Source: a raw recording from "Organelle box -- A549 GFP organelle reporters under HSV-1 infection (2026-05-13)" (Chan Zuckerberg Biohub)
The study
The collection films live A549 human lung adenocarcinoma cells, each well carrying one GFP-tagged organelle marker, either uninfected or infected with mCherry-tagged herpes simplex virus 1 at MOI 3, on a spinning-disk confocal every 3 h.

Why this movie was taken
It is one field of the uninfected control (well A3; 9 fields) for the LAMP1 marker; 16 fields of well B3 were infected. Nobody chose it for what it shows. Four panels of one field: top left, GFP-LAMP1 (lysosomes), maximum projection that may not span the whole cell depth; top right, label-free phase, one plane; bottom left, the viral mCherry channel, one plane, no virus added here; bottom right, Hoechst (DNA), one plane. 0.352 µm per pixel. Eight frames, at 0 to 21 h after virus was added to the infected wells; cells can move, divide or detach unseen between frames. Fluorescence is reduced in size, with fixed contrast and gamma 0.7; the brightest parts can saturate. No bleaching, drift or focus correction. Fields of one well may overlap and are not independent replicates.

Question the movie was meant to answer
Without virus, how do the LAMP1 signal, cell shape, nuclei and mCherry channel look over 21 h, as a comparison for the infected wells?

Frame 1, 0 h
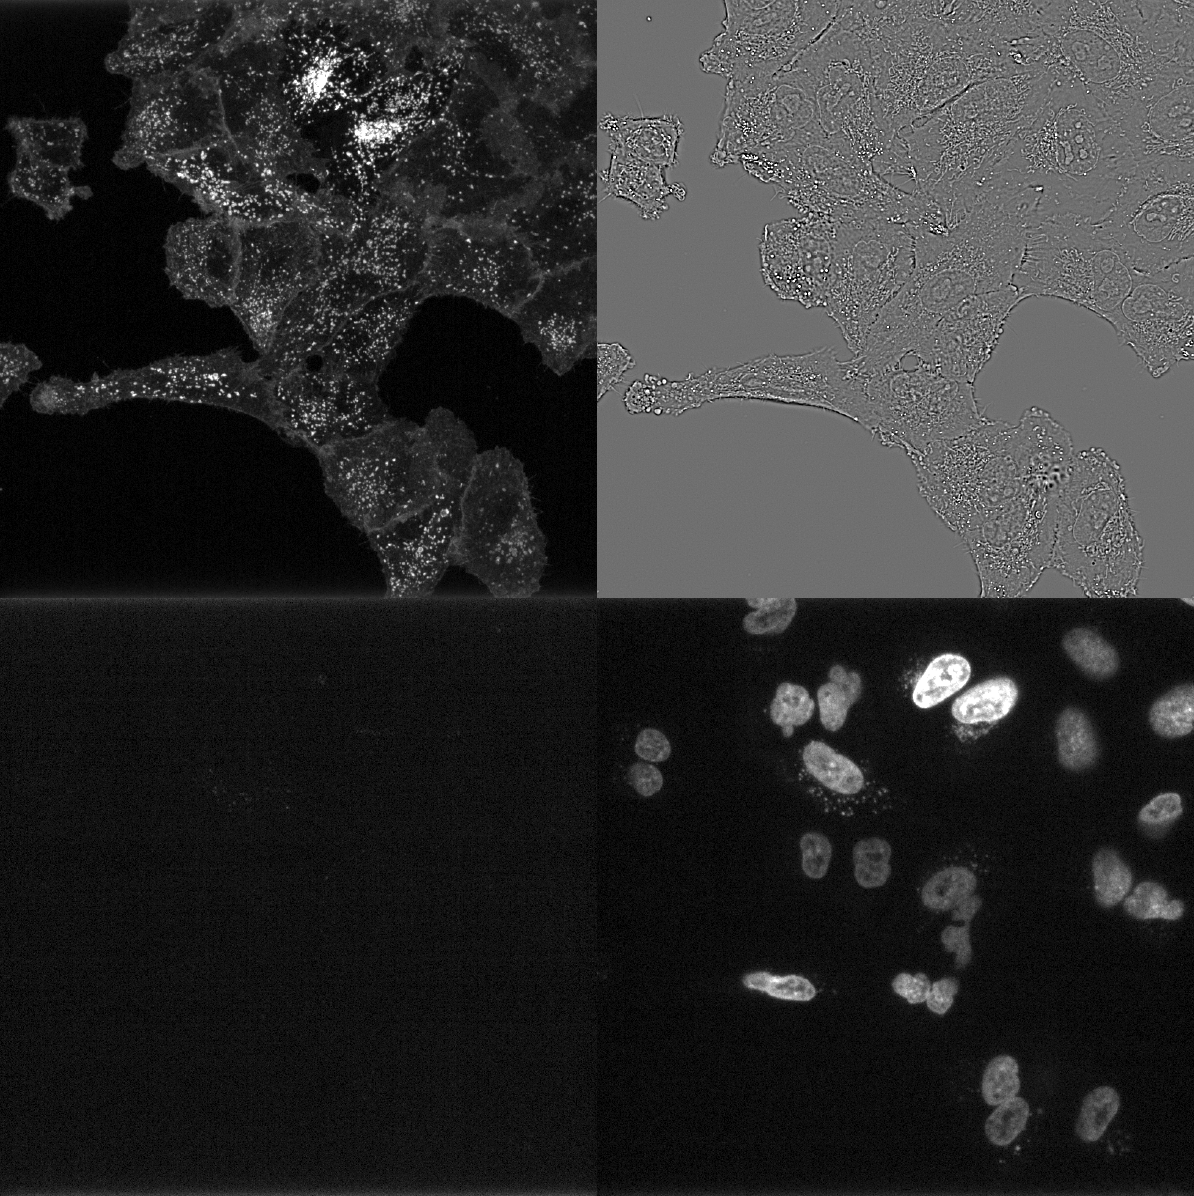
These are uninfected A549 lung epithelial cells, whose lysosomes receive cargo from endocytosis and autophagy and degrade it with acid hydrolases. LAMP1, a heavily glycosylated protein of the lysosomal membrane, also marks late endosomes, and some reaches the cell surface. Motors carry these organelles along microtubules, so their position can report nutrient state and stress. The experiment sets the baseline against which HSV-1 effects on lysosomes, cell shape and nuclei will be judged.

At 0 h the cells form a spread, attached sheet with free edges, one long protrusion and a few separate cells. Most scatter LAMP1 puncta through the cytoplasm, with a faint surface outline that fits LAMP1 in the plasma membrane. Two neighbours instead pack lysosomes densely beside their nuclei and have the brightest Hoechst nuclei; they may be sisters or simply cells that differ in expression and dye uptake. Hoechst specks outside several nuclei lie where LAMP1 is dense, so lysosomes have probably trapped this weakly basic dye, though cytoplasmic DNA is not excluded. Several nuclei are lobed or closely paired, so irregular nuclei exist here without virus. The mCherry channel is nearly dark; faint specks lie over lysosome-rich cells. Most sit in a third such cell rather than in the two with most GFP, so they are probably autofluorescence, not GFP leaking into the channel.

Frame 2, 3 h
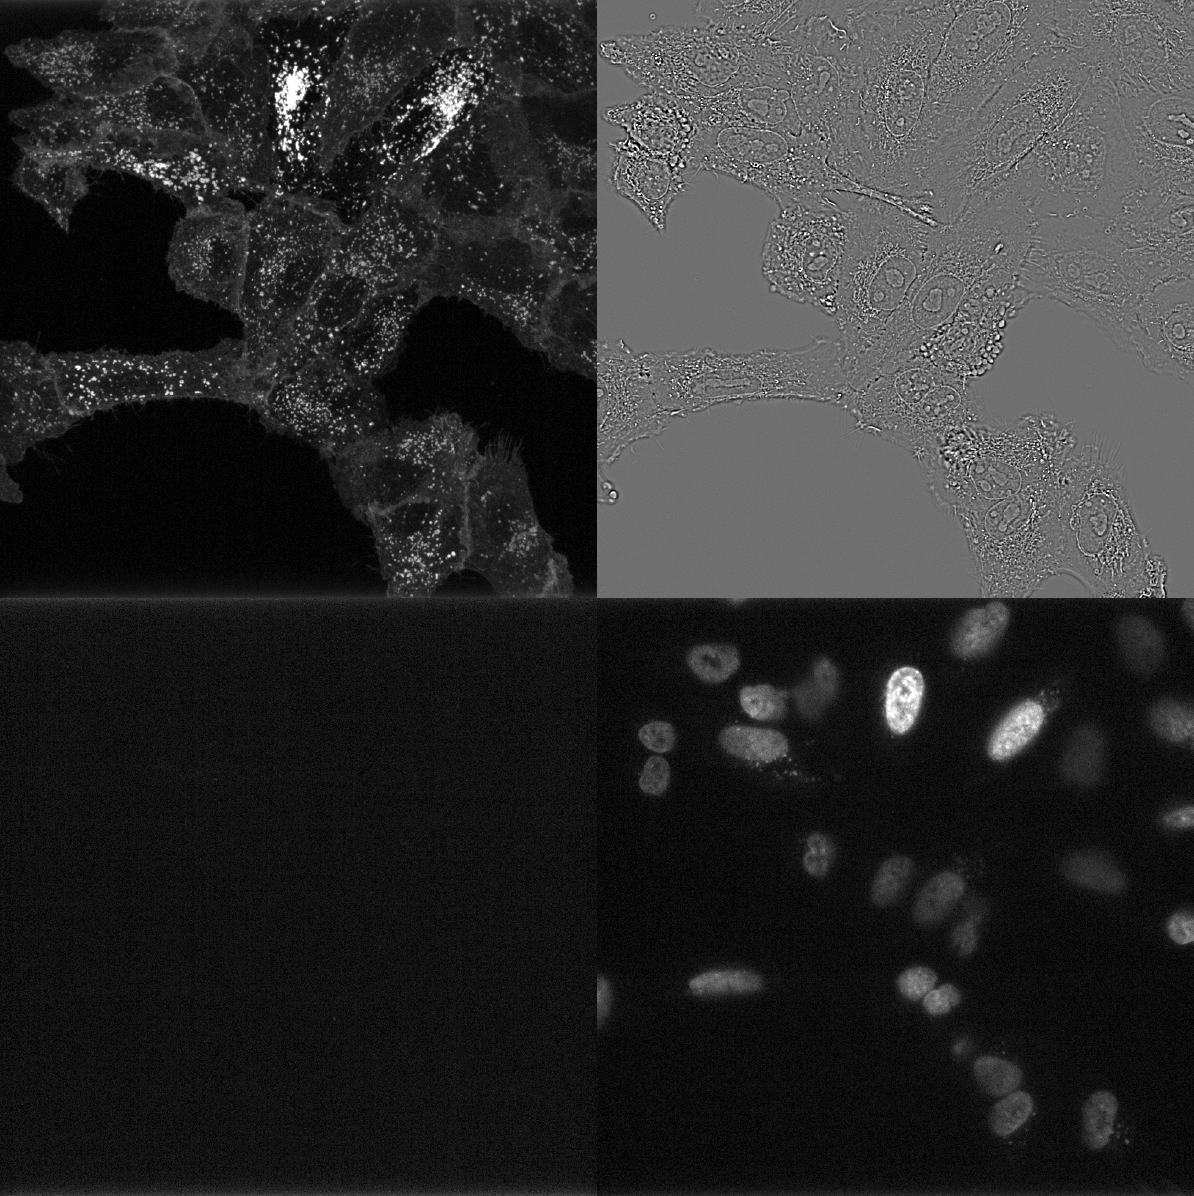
Without virus, the epithelial cells are migrating and remaking contacts rather than holding still. Cells at the upper free edge have spread outward to meet the formerly separate pair, and the long protruding cell now touches a neighbour, its nucleus carried the same way. The lowest free-edge cell bears thin fibres that are probably retraction fibres, left as its margin pulled back.

The two lysosome-rich cells have moved apart and elongated. Their LAMP1 clusters stretch along the cell axis, and one now lies off the far end of its nucleus. Microtubules and their organising centre have probably reoriented with the cells, carrying the lysosomes along; sister cells separating after an earlier division would also fit.

Near the lower cells, a small, dim Hoechst-positive body coincides with a dense granular patch in phase. It is probably the edge of a nucleus lying mostly outside the imaged plane in a compact, raised cell, because other compact cells in this frame look equally granular around intact nuclei; a dead-cell fragment is the alternative. Many nuclei look dimmer and smoother, but focus has changed, so this is not evidence of chromatin change. mCherry remains dark.

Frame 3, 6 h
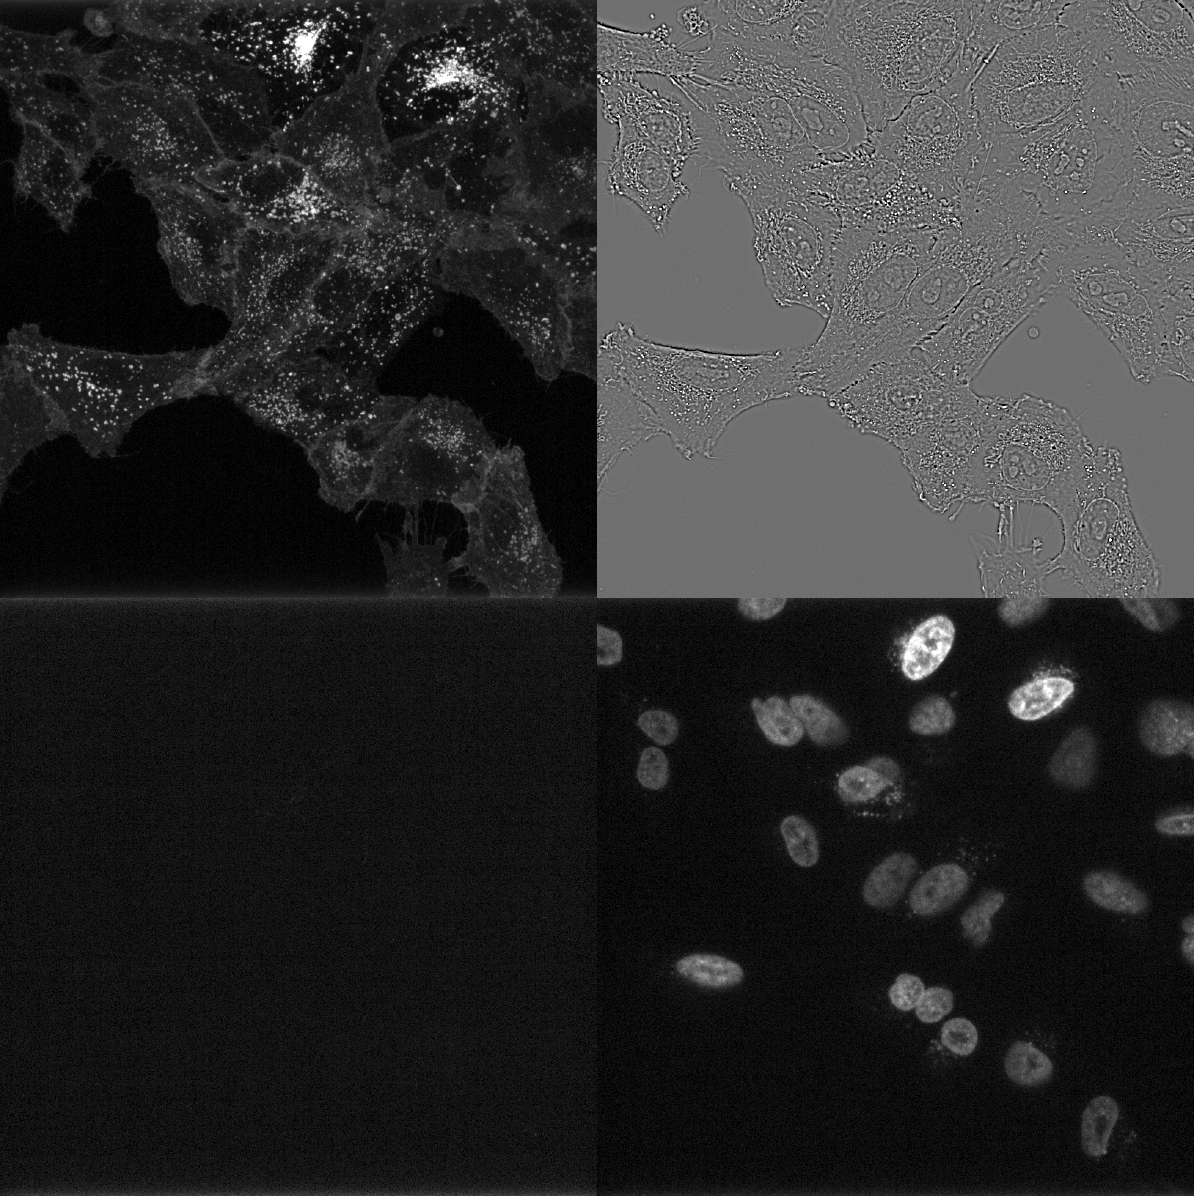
The uninfected sheet is still remodelling, now mostly by spreading. The long cell that bridged the gap has broadened into a fan. Two compact cells at the free margins, one of them blebby-edged, have flattened, and the lobed nucleus of one is now a smooth oval. Actin tension during spreading probably flattens nuclei this way, though rotation could look similar. Near the lower edge, thin strands span a new gap between cells, probably retraction fibres.

The two lysosome-rich cells have rounded out, and their LAMP1 is again a compact juxtanuclear cluster with scattered puncta around it. Dynein probably gathers lysosomes near the microtubule-organising centre as polarity relaxes. Hoechst specks sit in these clusters and in a third lysosome-rich cell, strengthening the dye-trapping explanation. That third cell has most likely crawled about 40 µm inward from the upper free edge, its lysosomes and specks going with it.

An intact round nucleus in a flattened cell now lies where the small Hoechst body and granular patch were, fitting a compact cell that has spread and brought its nucleus into the imaged plane, though a newcomer is possible. mCherry remains dark.

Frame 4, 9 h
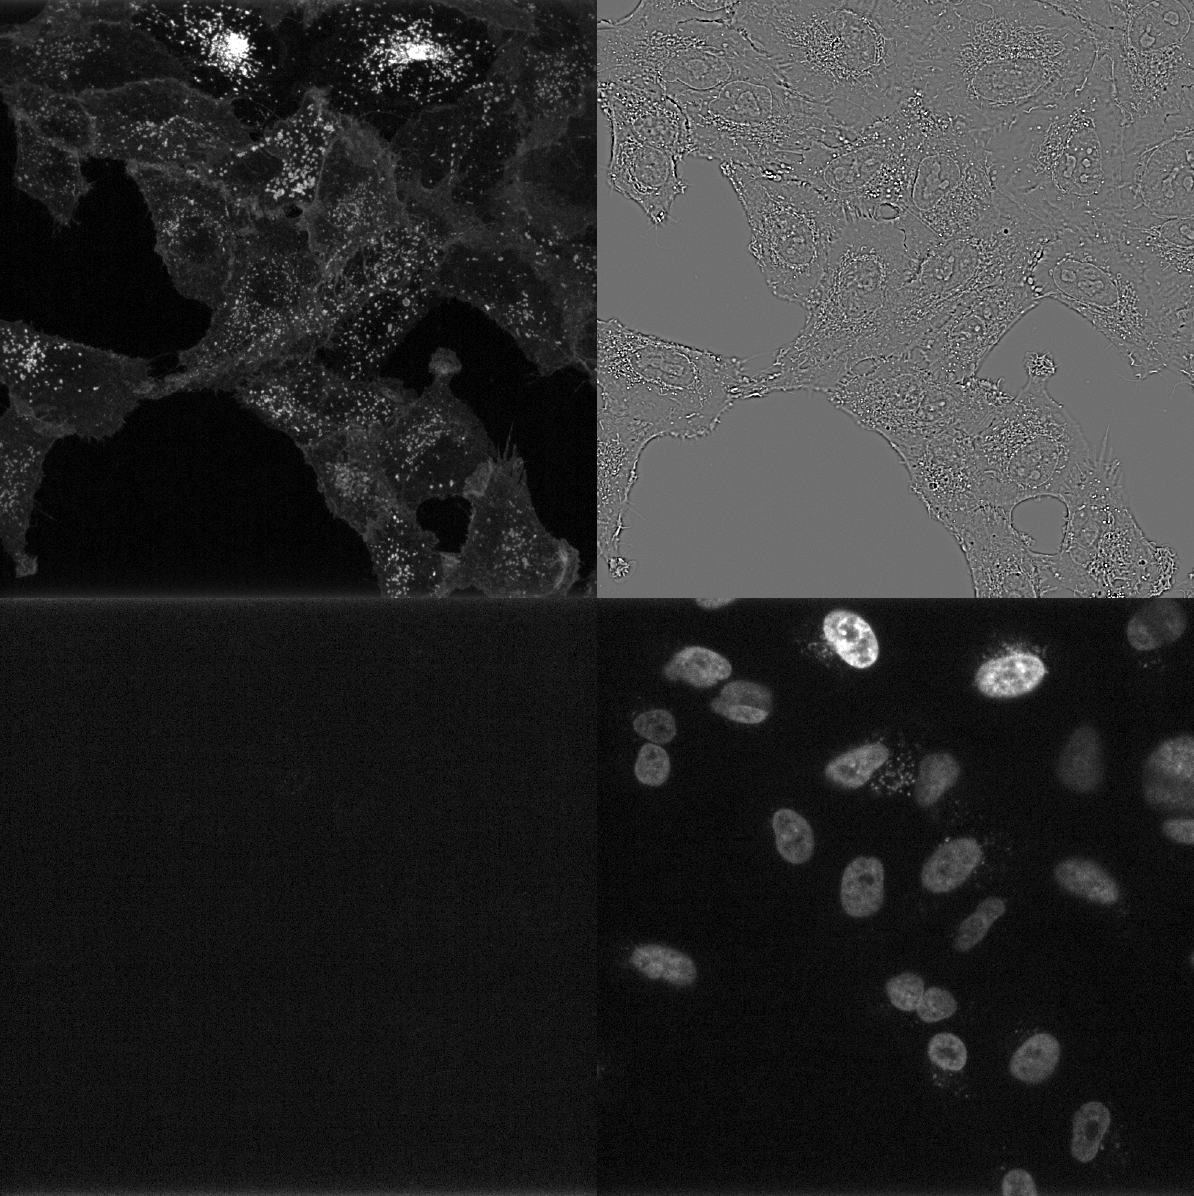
The uninfected cells keep crawling and reshaping, and their lysosomes travel with them. The fan-shaped cell has shifted away from the main sheet, drawing its contact into a thinner bridge; its LAMP1 puncta now concentrate on the side away from the bridge, and its smooth nucleus has become creased, so nuclear outline can change within 3 h without virus.

Near the lower edge, cells have spread where strands crossed the gap, reducing it to a smooth-edged hole. A neighbour now carries a blebby, LAMP1-positive knob on a short stalk, near where a small loose body lay earlier. It may be a retracting protrusion or captured debris.

The third lysosome-rich cell has spread its cluster into distinct large puncta, and the Hoechst specks have the same new distribution, further supporting dye trapping in lysosomes. The two brightest cells have moved, but keep compact clusters beside intact interphase nuclei; dynein-based positioning probably persists during migration. mCherry remains dark.

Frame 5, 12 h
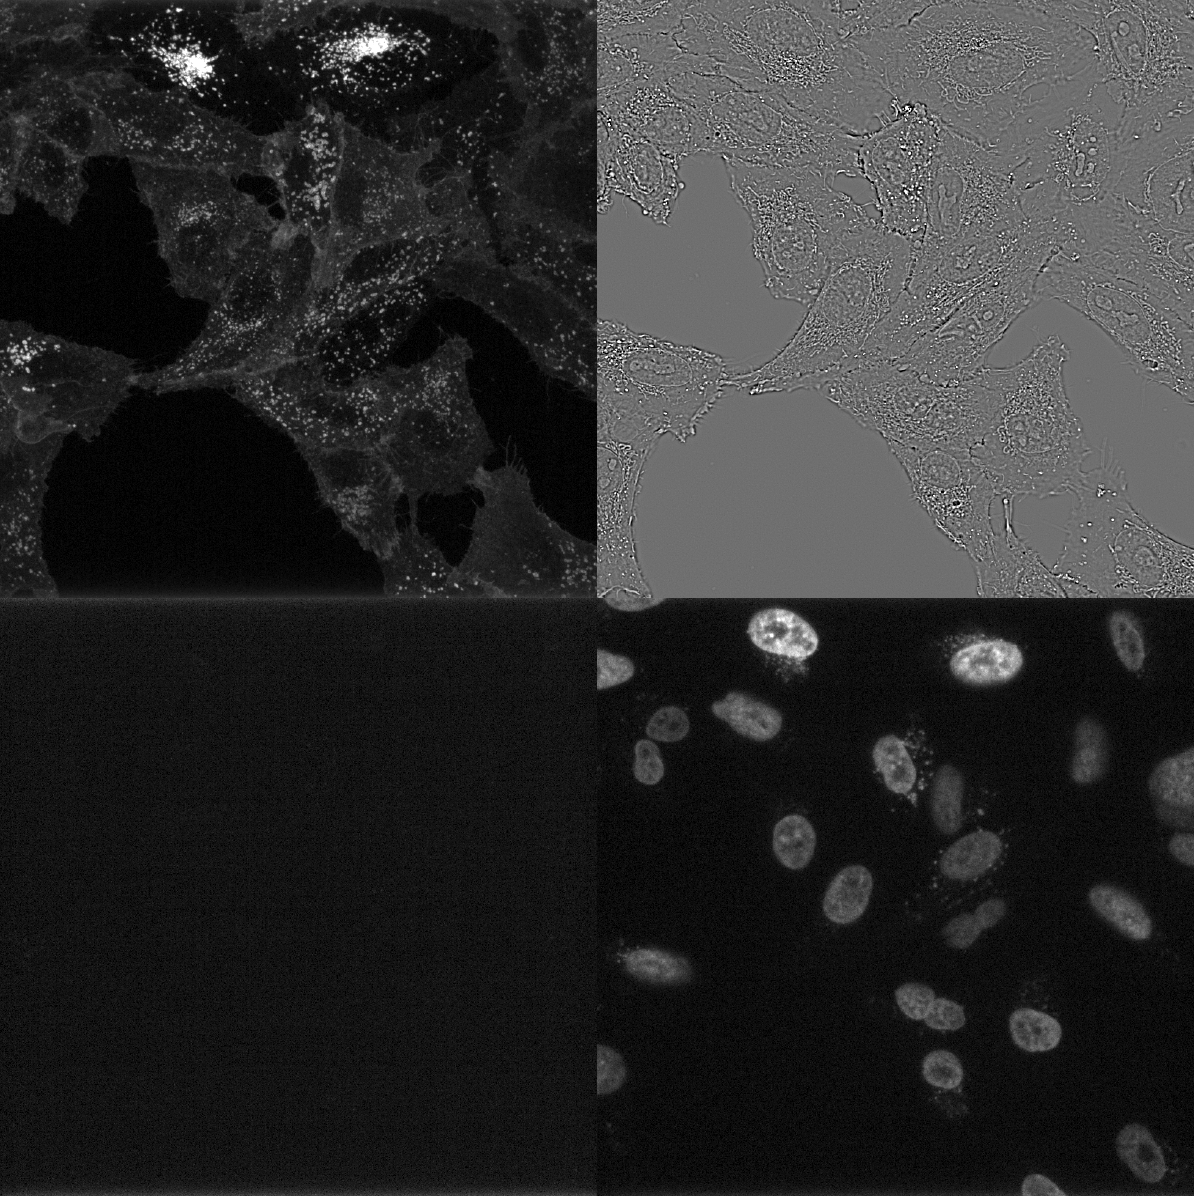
The uninfected sheet is spreading in some places and pulling apart in others. Near the lower edge, the hole has widened into a strand-crossed gap as the outer cell and its nucleus moved away, so the earlier closure was temporary. The stalked knob is gone, and its cell now ends in a spread, LAMP1-positive point. This favours a retracted protrusion that spread again, although debris could have detached unseen.

The third lysosome-rich cell has narrowed and gained a sharp phase-contrast edge, while the small hole beside it has widened, probably as actomyosin contraction outpulled its adhesion. Its nucleus has turned along the new long axis, and the LAMP1 puncta and Hoechst specks, which stay on the same flank, are now strung along the nucleus rather than massed off its end. In the central elongated cells, puncta lie in oblique rows along the cell axis, probably along aligned microtubules.

One of the two brightest cells has migrated by roughly a nuclear length, keeping its perinuclear cluster. No mitotic figure is evident, and mCherry remains dark.

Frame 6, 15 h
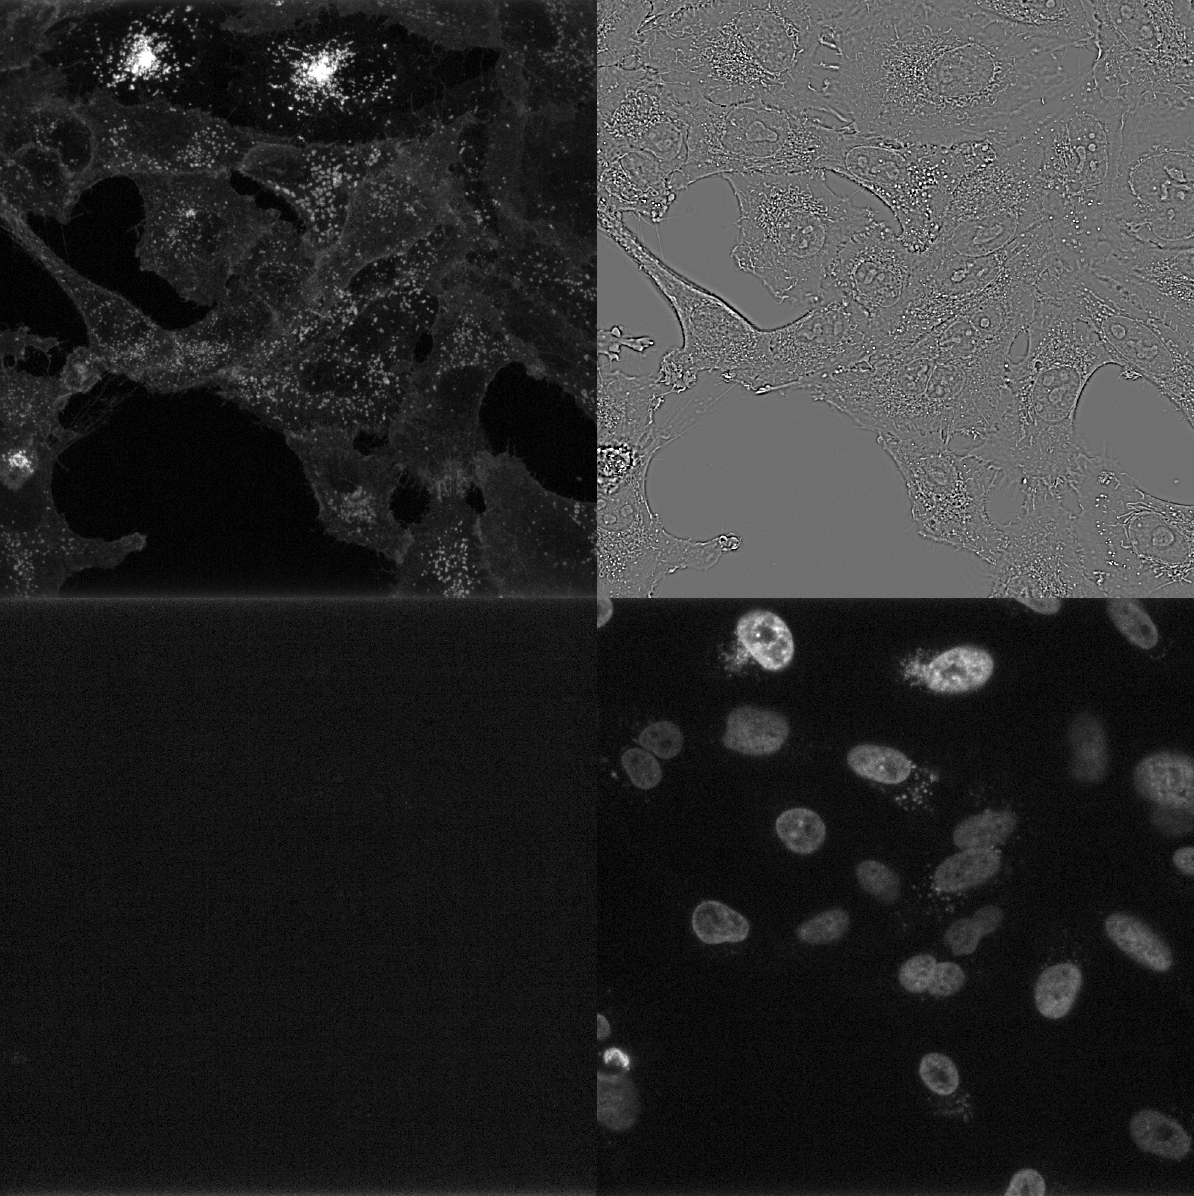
One cell appears to be dying without virus. At the left edge, beside the lower gap, a granular, rounded body about 16 µm across holds a compact LAMP1 mass and a bright crescent of condensed Hoechst-stained chromatin, which fits apoptosis. A very faint mCherry patch there is probably autofluorescence, since dying cells often gain it. The body may be the former fan-shaped cell, whose nucleus and large bright puncta are no longer where they were, or debris from elsewhere. A cell with a long trailing process now joins the sheet nearby; its puncta are small and dispersed, so it is more likely a newcomer than the fan cell.

Where one large oval nucleus lay beside the bridge, two nuclei now sit, each a little over half its area and with a third to two-fifths of its Hoechst signal. This suggests division and respreading within 3 h, unseen, though a cell moving in is possible.

The cell at the bottom edge has brought its lysosomes forward and spread across most of the strand-crossed gap, leaving two holes. In the two brightest cells, the LAMP1 clusters and Hoechst specks have swung around the nucleus, by roughly 70 and 40 degrees, probably through nuclear rotation or centrosome repositioning.

